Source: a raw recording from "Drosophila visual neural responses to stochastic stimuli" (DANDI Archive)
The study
The authors alter ion channel expression in single cell types of the fly's motion-detection circuit and ask how the timing of excitatory and inhibitory inputs to the direction-selective T4 and T5 cells relates to the speed tuning of motion detection. Mi1 is an excitatory medulla input to T4, which responds to moving light edges.

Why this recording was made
It is one of many in the collection, which includes control flies and flies with altered channels or receptors in Mi1. This is a female control with no manipulation listed (Mi1_GC6f). Mi1 neurons in the optic lobe of the living fly express GCaMP6f (grey, brighter when calcium rises), imaged by two-photon microscopy at 930 nm. One panel. The session used visual stimuli, but what was shown during this clip, and when, is not stored. The clip is an excerpt (raw frames 1897-2676 of 10105), 4 raw frames averaged per movie frame, about 0.31 s apart, 0 to 59.69 s, assuming 13 Hz (the series header says 3 Hz, taken to be an error). Smoothed by 1 px, fixed contrast, not corrected for bleaching; stored frames appear already motion-corrected, so black margins and jumps may occur. Stripes or uniform flicker are probably stray stimulus light. Scale not recorded; orientation may be rotated or mirrored. No structures are labelled. It was not picked for its content and may be uneventful.

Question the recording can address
Does Mi1 calcium fluorescence change during the session, and if so where, when and how uniformly across the field?

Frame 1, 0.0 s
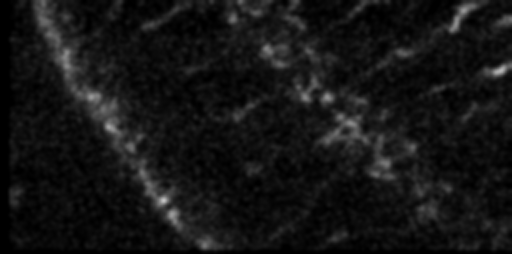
Mi1 is a columnar medulla neuron, repeated about once for each point in visual space. In published anatomy, its cell body lies outside the medulla and its main neurite runs inward through the column, branching in layers M1, M5 and M9-10. Lamina L1 cells, which release glutamate, are its main input: light reduces L1 release and lifts inhibition from Mi1, so Mi1 depolarises to brightening and its cholinergic terminals excite T4 dendrites in M10. L1 does not act alone, because Mi1 still responds to light after losing its own GluClα receptor, and GABA-gated inhibition also contributes (PMC6845231). Voltage-gated calcium entry makes GCaMP6f brighter, a slowed readout of depolarisation.

Here the Mi1 array is cut lengthwise: a continuous beaded sheet of processes bounds the neuropil, a parallel row of separate branched tufts lies deeper, and thin neurites run across between and beyond them. The sheet's outward curve suggests distal M1, which would make the tufts M5 and put M9-10 at or beyond the field edge; the layers are unlabelled, so this is tentative. Fluorescence is modest in most arbors and stronger in a few neurites beyond the tufts. Indicator level, neurite thickness and focal plane could explain that unevenness, so one frame sets a reference but cannot show which cells are active.

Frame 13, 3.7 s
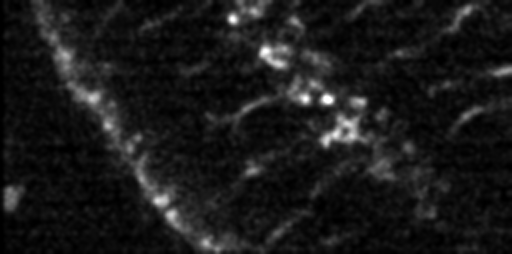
Calcium in Mi1 rises in two pulses, led by a few neighbouring columns of the deeper tuft row. The first spans about 0.9-1.8 s: a pair of beads doubles in brightness, the adjoining tufts gain less, and all have fallen back by 2.2 s. The second is larger but broken. The beads, the star-shaped tuft and a tuft nearer the row's near end peak at 3.1 s, lose over 40% by 3.4 s and regain it by 3.7 s, when a further arbor at that end joins. The opposite-end tuft rises only slightly. Because Mi1 is retinotopic, local brightening in part of visual space probably depolarised these cells and opened voltage-gated calcium channels, though spontaneous activity is possible without stimulus timing.

The boundary sheet is steadier but not silent, gaining about a quarter at 0.9 s and again at 3.7 s; it does not share the 3.4 s dip, which points to the tufts rather than a loss of detection. A possible cell body outside the sheet roughly triples in brightness, mostly after 2 s, and connecting neurites become clearer, so a focal shift toward these structures probably enlarges the second pulse. The first pulse, which lacks that companion change, is cleaner evidence for calcium.

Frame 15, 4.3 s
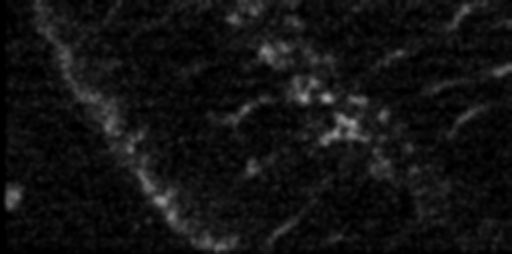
Calcium in the active Mi1 tufts is falling back, and the second pulse is ending in several neighbouring columns together. The bead pair and the tuft at the near end of the row dim by about a fifth by 4.0 s, then drop steeply by 4.3 s. The star-shaped tuft also fades mostly in that second step, keeping its outline. With calcium entry reduced, extrusion and buffering probably clear the remainder, at a speed GCaMP6f can report. Either the cells repolarised as local brightness fell, or their response relaxed during steady input; without stimulus timing these cannot be separated.

The boundary sheet dims too, losing about a third by 4.0 s, before the tufts' steeper step, so the decline is less confined to the deeper arbors than the rise appeared. Some of that may be focal: a link between the star and a neighbouring bead appears only at 4.0 s, and the brightest neurites beyond the tufts fade. The possible cell body keeps most of its brightness, losing about a sixth while the tufts lose 40-55%, which argues against a uniform loss of signal across the field.

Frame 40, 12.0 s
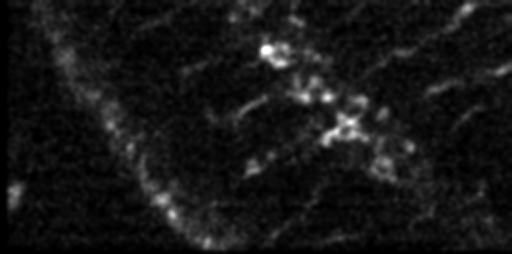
Calcium in the Mi1 tufts falls to a low near 6.5-6.8 s, partly recovers in some columns, then rises across the row from 10.8 s. A brief partial rise at 5.5 s precedes the low. The bead pair recovers first, by 7.7-8.0 s, but then fluctuates, and the tuft toward the opposite end brightens modestly by 9.5 s while the star stays weak. That uneven recovery suggests that neighbouring Mi1 cells receive separately timed input, as retinotopic L1 drive would provide, though spontaneous activity remains possible. At 10.2-10.5 s the whole field dims, including the possible cell body, the sheet and the dark neuropil, so a detection change or movement probably resets the signal there. The beads, star and both tufts then jump together at 10.8 s, and the star and near-end tuft keep climbing to 12.0 s.

Focus contributes as well: the cell body fades and returns with the star, so it is not a stable reference. Focus alone poorly explains 12.0 s, however. The cell body and sheet are only about a tenth brighter than at 4.3 s, yet the near-end tuft is more than twice as bright and the star about two-thirds brighter, favouring a calcium rise in the deeper arbors.

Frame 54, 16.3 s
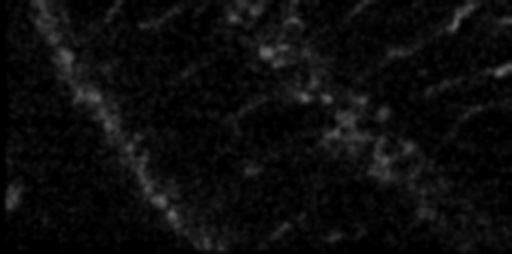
Calcium in the near-end Mi1 tuft overtakes that in the star, then the row loses its signal together. By 12.6-12.9 s the near-end tuft is about 1.4 times as bright as the star, where the two had been nearly equal at 4 s, although the possible cell body and boundary sheet are close to their 4 s levels. The star dips at 12.6 s, recovers by 13.8 s and stays weaker than its neighbour through 15.4 s; the opposite-end tuft brightens only by 15.7 s. A shift of focus alone poorly explains such a change between neighbours, so these columns probably carry different calcium, through separate L1-relayed drive or spontaneous activity.

The fall takes two steps, at 16.0 and 16.3 s. The near-end tuft, beads and star end about 60-70% lower, and the opposite-end tuft is halved. A common loss of drive, such as dimming over a wide patch of visual space, could let L1 glutamate inhibit many Mi1 cells at once. But the sheet also loses nearly half its brightness, the cell body and the brightest deeper neurites lose over a third, and the dark neuropil darkens. A field-wide change therefore exaggerates the drop, and this fall is weak evidence for shared inhibition.

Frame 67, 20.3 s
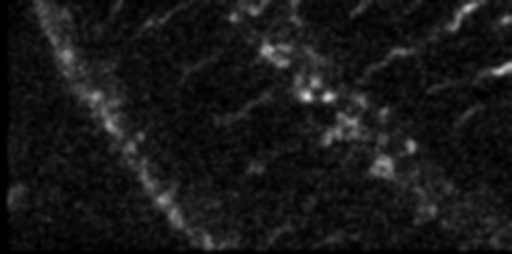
Calcium in most Mi1 tufts stays low for nearly four seconds after the fall, then begins to climb. The bead pair and the tufts on either side of the star brighten at 16.9 s and drop by 17.5 s, but the star and near-end tuft remain at half their 15.7 s level or less, so the low persists rather than reversing. By 16.6 s the boundary sheet and the deeper neurites beyond the tufts have recovered while the tufts have not. That difference could mean weak drive to the deeper arbors, but the star now looks like a single strand and the possible cell body keeps fading, so the focal plane has probably moved away from these arbors.

Between 19.7 and 20.3 s the beads, star, near-end tuft and opposite-end tuft all roughly double together. A shared onset suits brightening over a wide patch of visual space that relieves several columns from L1 glutamate. It is weaker evidence than a local rise would be, because the cell body nearly doubles too, returning to its 16.3 s level, the sheet gains about 40%, and the star regains part of its outline. The faint arbors farthest along the row rise only about 30%. Returning focus or a field-wide change probably contributes alongside calcium.

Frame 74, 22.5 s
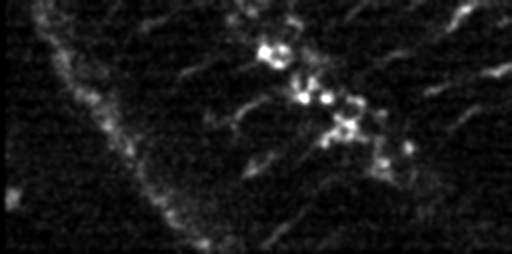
Calcium in Mi1 keeps climbing, but the shared onset at 20.3 s now splits into different time courses. The bead pair rises first and is near its peak by 21.5 s, then fluctuates around it. The near-end tuft dips slightly at 21.2 s, climbs steeply by 21.5 s and stays high. The star rises by 20.9 s, slips back, then brightens again through 22.5 s. The tuft beyond it toward the opposite end gains little, and the faint arbors farther along fade. Sustained fluorescence suggests continued depolarisation and calcium entry rather than one brief pulse; separate local brightness histories, relayed through L1, could give each column its own course, though spontaneous activity remains possible.

Focus has shifted too. The possible cell body doubles from 20.3 to 22.5 s and the neurites between sheet and tufts become clearer, while the sheet and faint arbors dim after 20.9 s. That exchange is what a moving focal plane would produce, so the sheet's dimming is not independent support for calcium. A comparison with 4.0 s helps: cell body and sheet are then similarly bright, yet the beads and near-end tuft are now about half as bright again and the star about a quarter. Some of the rise therefore probably reflects calcium in these columns.

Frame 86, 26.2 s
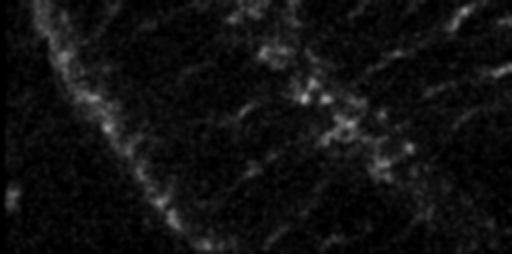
Calcium in the near-end Mi1 tuft falls steeply while the star holds, reversing the order of the two columns. Between 22.5 and 24.3 s the near-end tuft loses over half its signal and the bead pair over 40%, but the star loses only about a tenth. The possible cell body and boundary sheet change little, so a focal shift or uniform loss poorly explains the difference. Drive to these columns probably weakened separately, or their responses relaxed at different rates. This is strong evidence in the clip for column-specific calcium.

At 24.6-24.9 s most of the row brightens again: the star and the small tuft beside it exceed their 22.5 s level, while the beads and near-end tuft recover only partly. The rebound is less certain, because the cell body and a connecting neurite brighten too. The tufts fall through 25.5 s, with the near-end tuft and beads losing over 40% and the star about a third, while the cell body and sheet lose only about a tenth, which better supports calcium clearance. The beads briefly double back at 25.8 s. By 26.2 s the beads, star, near-end tuft and cell body are all lower, but the sheet persists, so focus probably deepens this last fall.

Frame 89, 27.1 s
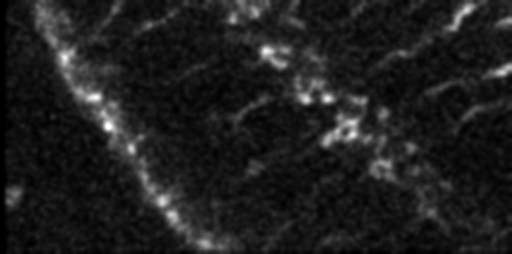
Calcium in Mi1 may be rising again, but this jump is the least specific so far. The active arbors stay low after the shared fall, and at 26.8 s the whole field is dim, including the boundary sheet, the possible cell body and the dark neuropil. At 27.1 s, within about 0.3 s, almost every Mi1 structure roughly doubles: the star and near-end tuft gain slightly more, the beads, opposite-end tuft, sheet and deeper neurites about twofold, and the cell body somewhat less. Against 26.5 s, before the dim frame, most gains are nearer one half.

A wide brightening of visual space could depolarise many Mi1 cells at once, lifting calcium in both layers of arbors. Dark areas within and outside the neuropil lighten too, which Mi1 calcium would not readily explain. Added stray light of that size could supply only a small part of the gain in the arbors, so a near-uniform change in detection, or a stimulus that adds stray light while truly activating Mi1, fits better. The cell body ends clearly brighter than at 26.2 s, in keeping with a field-wide change. The tufts' modest excess leaves room for local calcium entry but does not establish it.

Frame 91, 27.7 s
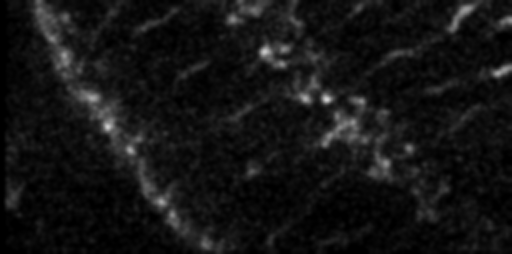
Calcium in the deeper Mi1 arbors may have risen at 27.1 s, because the tufts outlast part of the field-wide lift. By 27.4 s the boundary sheet loses nearly a third and the tissue outside it darkens again, yet the near-end tuft brightens a little more, the star holds and the beads lose only about a tenth. The dark neuropil between arbors stays partly raised, so the background has not fully returned either. A few columns may therefore keep elevated calcium, but the evidence is limited to one time step.

By 27.7 s the star and near-end tuft each lose well over a third, the near-end tuft keeping its brightest spot, while one of the paired beads holds and the opposite-end tuft loses less. Different loss of L1-relayed drive between columns could produce this, with calcium clearance following. Focus is the stronger explanation: the possible cell body and connecting neurites fade by about the same proportion as the star, while the sheet barely changes. The star's ring also blurs into strands, and different neurites come into view between sheet and tufts. This second fall is therefore weak evidence for repolarisation.

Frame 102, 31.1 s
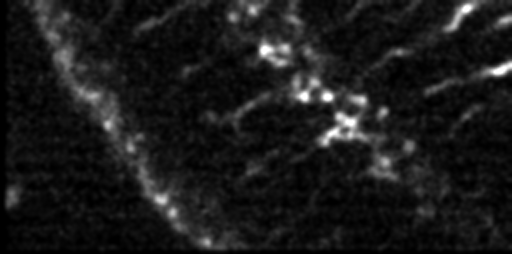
Calcium in Mi1 probably rises steeply after a low period, but the jump is shared more widely than one group of columns. The star, near-end tuft, bead pair and the small tuft beside the star all brighten in two steps between 30.5 and 31.1 s, the star to about two and a half times its level. The opposite-end tuft gains about half, the boundary sheet only a tenth, and the faint arbors beyond fade, with the dark neuropil unchanged, so stray light cannot explain it. Local brightening relayed through L1 could depolarise these neighbouring columns together, though spontaneous activity remains possible.

However, the possible cell body and the brightest neurite beyond the tufts each gain about 70%, and the connecting neurites nearly double. Calcium could spread through whole Mi1 cells, but a small focal shift toward their axons would do the same, so the jump is not proof of local entry. The preceding dip is weaker still. The beads and opposite-end tuft brighten by 28.9 s; at 29.2 s the tufts, sheet and deeper neurites all lose over 40% as the neuropil darkens, and at 29.5 s the field blurs before partly recovering at 29.8 s, suggesting a field-wide change and brief movement more than repolarisation.

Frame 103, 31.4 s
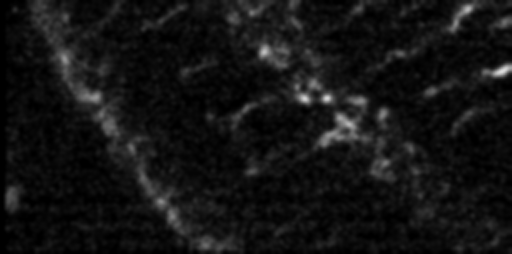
Calcium in the active Mi1 tufts probably falls straight after its steep jump, making the 31.1 s peak a single brief step. Within about 0.3 s the near-end tuft, star, beads and small tuft lose similar proportions, roughly 40-50%, so the columns do not clearly differ. The near-end tuft keeps mainly its one bright spot, and the bead pair is still the brightest part of the row. If L1-relayed drive weakened, calcium entry would stop and clearance could lower GCaMP6f this quickly.

Much of the drop is not specific to the tufts. The boundary sheet, the brightest deeper neurite and the connecting neurites each lose about a third, the opposite-end tuft loses nearly 40% and changes outline, and the star's arms soften while its overall shape remains. The possible cell body fades by only about a sixth, so the loss is not perfectly uniform. A peak this short, gained and lost across tufts and neurites together, is more likely to include a focal or field-wide change than a large local calcium transient.

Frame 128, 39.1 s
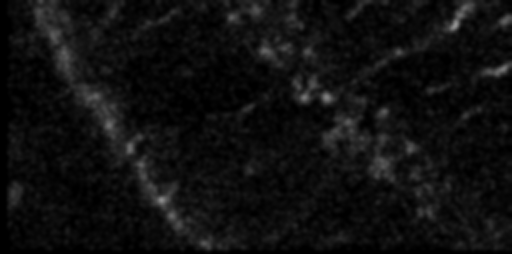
Calcium in the star-shaped Mi1 tuft climbs to its highest level so far at 33.8 s while the near-end tuft lags, so the 31.4 s dip interrupted a longer rise. By 34-35 s the near-end tuft is only about 0.6 times as bright as the star, where the two matched at 30.5 s. The beads and small tuft rise with the star but do not pass their earlier peaks, and the whole group dips briefly at 33.2 and 34.5 s. The star is nearly as bright again at 35.4 s. The possible cell body and boundary sheet do not brighten to match after 33.8 s, so a local difference in calcium, from L1-relayed drive or spontaneous activity, is the best explanation for the star's lead.

The star then loses about 40% by 35.7 s and all the tufts drain until 39.1 s, the beads more slowly. Calcium entry may have tapered, but the focal plane also moves: from 36 s the sheet, opposite-end tuft and deeper neurites brighten while the cell body fades by more than half and the star blurs. This exchange probably deepens the low considerably. Persistent deeper neurites and sheet argue against bleaching alone.

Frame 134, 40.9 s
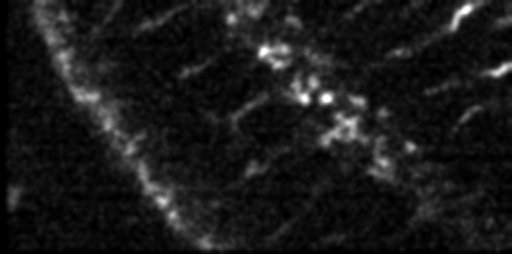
Calcium in the active Mi1 columns recovers from the low in two steps, a weak rise and then a steep shared jump. By 39.7 s the beads, near-end tuft and opposite-end tuft brighten and the star partly re-forms, but all sag again by 40.6 s. The boundary sheet and several neurites come up over the same period and the star sharpens, so this first step may be mostly focus returning, which supports focal drift having deepened the 39.1 s low.

The second step is better evidence for calcium entry. Within about 0.3 s the near-end tuft, beads, star and small tuft beside it all brighten strongly, largely keeping their 40.6 s outlines, while the sheet changes little, the opposite-end tuft gains less and the faint arbors beyond it do not rise. As at 31.1 s, shared L1-relayed brightening could depolarise these neighbours together, though spontaneous activity remains possible. Connecting and outer neurites also strengthen, through calcium in the axons or some remaining focal shift.

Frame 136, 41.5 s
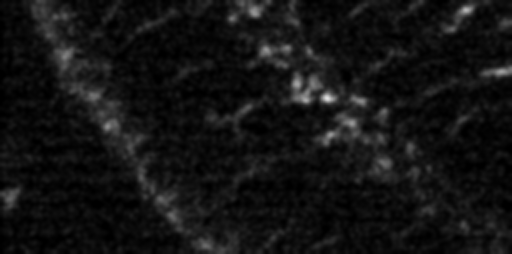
Calcium in the active Mi1 columns probably starts falling straight after the shared jump, making the 40.9 s peak another brief one, as at 31.1 s. The near-end tuft and star lose signal in both steps to 41.5 s, ending at about half. The paired beads lose a third, but one stays among the brightest spots in the row and the fine branches beside them fade much less. If L1-relayed drive weakened, calcium entry would drop and clearance could lower GCaMP6f this fast.

Focus or a field-wide change probably accounts for much of it, though. The star's ring breaks into strands, the opposite-end tuft blurs, and the sheet and brightest deeper neurite each lose about 40%. The possible cell body instead becomes clearer, although the tissue barely moves sideways, which suggests movement in depth. An arbor just beyond the near-end tuft holds at 41.2 s and then fades by about a fifth, so the loss is not uniform. This repeated pairing of a brief peak with changing outlines makes focus a likelier contributor to the 40.9 s jump than I allowed.

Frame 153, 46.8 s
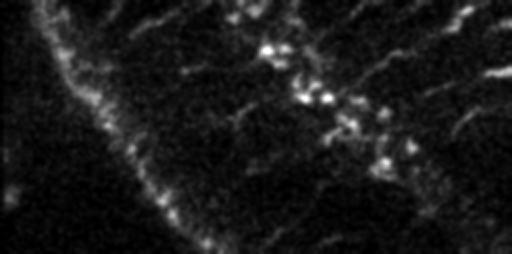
Calcium in the Mi1 columns may rise gradually, but repeated field-wide steps make its course hard to read. The near-end tuft, star and beads brighten at 42.5-42.8 s and dim together by 43.4 s. At 44.3 s the star and end tufts are blurred; their sharper outlines at 44.9 s suggest that focus exaggerated the low and began the recovery. At 45.8 s the beads and near-end tuft are 40-50% above their 44.9 s level and the star about a quarter. At 46.2 s all of them fall back, along with the sheet, deeper neurites and dark neuropil, before recovering by 46.8 s.

Beneath these steps the beads and both end tufts are higher at 46.8 s than at 44.9 s, including the opposite-end tuft, which gained little in several earlier rises; the star reaches the same level as at 45.8 s. Brightening over a wider patch of visual space could relieve more columns from L1 glutamate, though spontaneous activity remains possible. But the sheet and deeper neurites brighten as much as the tufts, while the possible cell body fades. That pattern fits a focal shift toward sheet and opposite-end arbors at least as well, so this broad rise is weak evidence for calcium entry.

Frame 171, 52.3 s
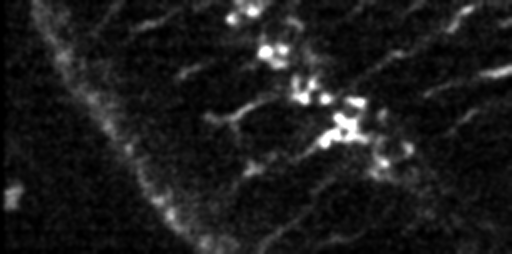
Calcium in the Mi1 columns fades briefly, surges across the whole row, dips, and then builds to one of the strongest peaks of the clip. By 47.7 s the near-end tuft, star and beads dim and blur. From 48.3 to 49.2 s every tuft brightens, including the opposite-end one, which reaches its highest level so far as the star doubles. The sheet and deeper neurites also peak at 48.9 s, so this broad surge may combine wide visual drive with a field-wide change. At 49.5-50.2 s the row falls back by half or more in the star and near-end tuft.

The tufts jump again at 50.5 s. The star, beads and small tuft then climb to 52.3 s, while the near-end tuft and the arbor beyond it jump last and the opposite-end tuft stays below its 49.2 s peak. Prolonged local brightening relayed through L1 could sustain calcium entry here. But from 50.2 to 52.0 s the possible cell body doubles in step with the star, connecting neurites strengthen, and from 50.5 s the sheet dims by over a quarter. A focal shift toward the star and its axon explains much of this climb, although calcium rising through the same cells could add to it.

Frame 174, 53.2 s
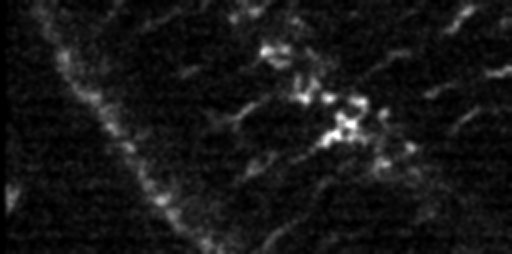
Calcium in the Mi1 columns begins to drain straight after the 52.3 s peak, and the columns that joined the rise last lose it first. The arbor beyond the near-end tuft falls by a third by 52.6 s and the near-end tuft by about a quarter, while the star and beads lose little through 52.9 s. The near-end tuft partly recovers at 52.9 s, then it, the star and the beads drop together by 53.2 s. The star began near display saturation, so some earlier loss may be hidden. It remains the brightest arbor, so its calcium has not returned to the earlier lows.

The star keeps its ring and the near-end tuft its bead pattern as they dim, so reduced calcium entry and clearance can explain part of the fall, as drive relayed through L1 weakened at different times across columns. The sheet sharpens and dims by only about an eighth, arguing against uniform signal loss. However, the possible cell body loses a third and changes outline, about the same proportion as the star, so a focal shift probably contributes as much as calcium.

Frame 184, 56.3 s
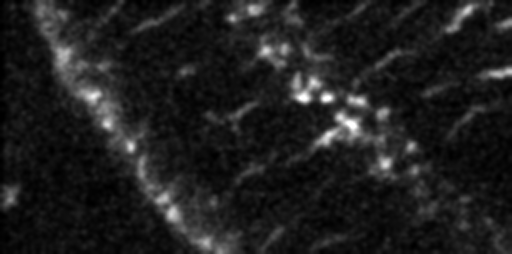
Calcium in the active Mi1 columns may surge back, so the 53.2 s fall was a short trough rather than the start of the drain I described. By 53.8 s the star, paired beads and small tuft beside the star brighten with their outlines kept, and the near-end tuft peaks at 54.2 s. Renewed L1-relayed drive could reopen calcium entry, though spontaneous activity remains possible. It is not well separated from other causes, because the possible cell body and the sheet gain about a third as well, much as the star and beads do, and the opposite-end tuft gains more.

The row then falls together by 54.8 s. Dimming of the sheet, cell body and most deeper neurites suggests that movement or focus exaggerates this. Recovery at 55.4 s is partial and unsteady. By 56.3 s the beads and star rise again while the near-end tuft gains less and stays weak, so columns still differ. The star does not regain its ring, and the sheet, opposite-end tuft and deeper neurites brighten by about 30-40% with the dark neuropil, so this last rise is probably partly a focal or field-wide change; calcium in the star nevertheless seems well below its peak.

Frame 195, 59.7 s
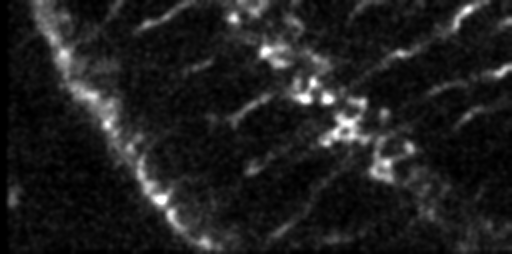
Calcium in the active Mi1 columns peaks briefly and eases for about two seconds, while fluorescence in the boundary sheet and opposite-end tuft climbs to its highest of the clip. By 56.9 s the beads, near-end tuft, star and opposite-end tuft brighten together, but the surrounding neuropil lightens too, so a field-wide change probably adds to this peak. The near-end tuft and beads lose about a quarter by 58.8-59.1 s; the star fluctuates. The opposite-end tuft dips at 57.8 s, recovers, and peaks at 59.4 s.

Focus changes during this interval: the star regains its ring and extra arms, a long neurite emerges between sheet and tufts, and the sheet sharpens as the possible cell body fades. That exchange can account for much of the sheet's rise, although wider drive to Mi1 is possible. From 59.1 to 59.7 s the beads and near-end tuft brighten by more than a quarter with outlines kept, against less than a tenth in the sheet, which allows for renewed calcium entry through L1-relayed drive.

Across the clip, Mi1 fluorescence fluctuates repeatedly and unevenly, most clearly in the deeper tufts. Sheet, tufts and deeper neurites are brighter at the end than at the start, so bleaching does not dominate. Without stimulus timing, visual and spontaneous activity cannot be separated.

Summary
Mi1 is a columnar neuron. In published circuits, brightening lowers glutamate release from L1 and relieves Mi1 from inhibition, with GABA-gated inhibition also contributing (PMC6845231). Mi1 then depolarises, calcium enters, and cholinergic output excites T4. Here GCaMP6f reports that calcium in a beaded boundary sheet (tentatively M1), a deeper row of tufts (tentatively M5) and connecting neurites.

Three kinds of change overlap. First, neighbouring columns changed relative to each other: the near-end tuft was about 1.4 times as bright as the star at 13 s, 1.2-1.3 times at 22 s, 0.7 at 25 s, 0.6 at 34-35 s, again 1.2 near 40-47 s and 0.7 at 53 s. Second, on a scale of seconds, the star and connecting neurites brightened and faded with a possible cell body, while the upper sheet, faint arbors and deeper neurites often changed in the opposite sense, as a moving focal plane would produce. Third, brief steps, mostly at 0.6-0.9 Hz, affected nearly every structure together. Lows came near 6.5, 16.3-20 and 39 s; the strongest tuft signals came at 49.2, 52.3, 53.8-54.2 and 56.9 s. The sheet was brightest at 59.7 s.

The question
Partly answered. Mi1 fluorescence changes repeatedly and non-uniformly. The star, near-end tuft and beads vary most; the sheet is steadier until it about doubles over the last five seconds. The best evidence for local calcium is the reversal between near-end tuft and star (12-15, 22.5-24.9 and 33-35 s), where cell body and sheet are similarly bright, with the bead-led pulse at 0.9-1.8 s as further support. The jumps at 10.8, 27.1, 31.1, 40.9 and 46.8 s and falls at 16.3, 26.8, 29.2 and 46.2 s are largely field-wide. Much of the climb to 52.3 s follows the cell body, so its amplitude is unreliable. Most structures end brighter than they began, so bleaching does not dominate. Without stimulus timing, the cause stays unknown.

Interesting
1. Near-end tuft and star swap dominance over several seconds. In published work, Mi1 responses to a 5 s flash relax to a plateau within 2 s (PMC6845231), so such swaps may need changing local input rather than one steady step. A tilting focal plane is the main alternative. Moderate confidence. Volumetric imaging with a calcium-insensitive red reference and timed local flashes would test it.

2. The fast fluctuation is shared by tufts, neurites, sheet and, more weakly, the cell body, with dark areas changing too. Field-wide flicker that activates Mi1 while adding stray light, a detection change or movement could cause it. Two other control recordings show weaker sharing. Low confidence in the cause; the true rhythm may be faster and aliased. Recording stimulus light and unaveraged frames would help.

3. The sheet and opposite-end tuft brighten late as the possible cell body fades. Either drive spread to more columns or the plane moved. Low confidence. The same red reference, with walking or flight recorded, would separate these.

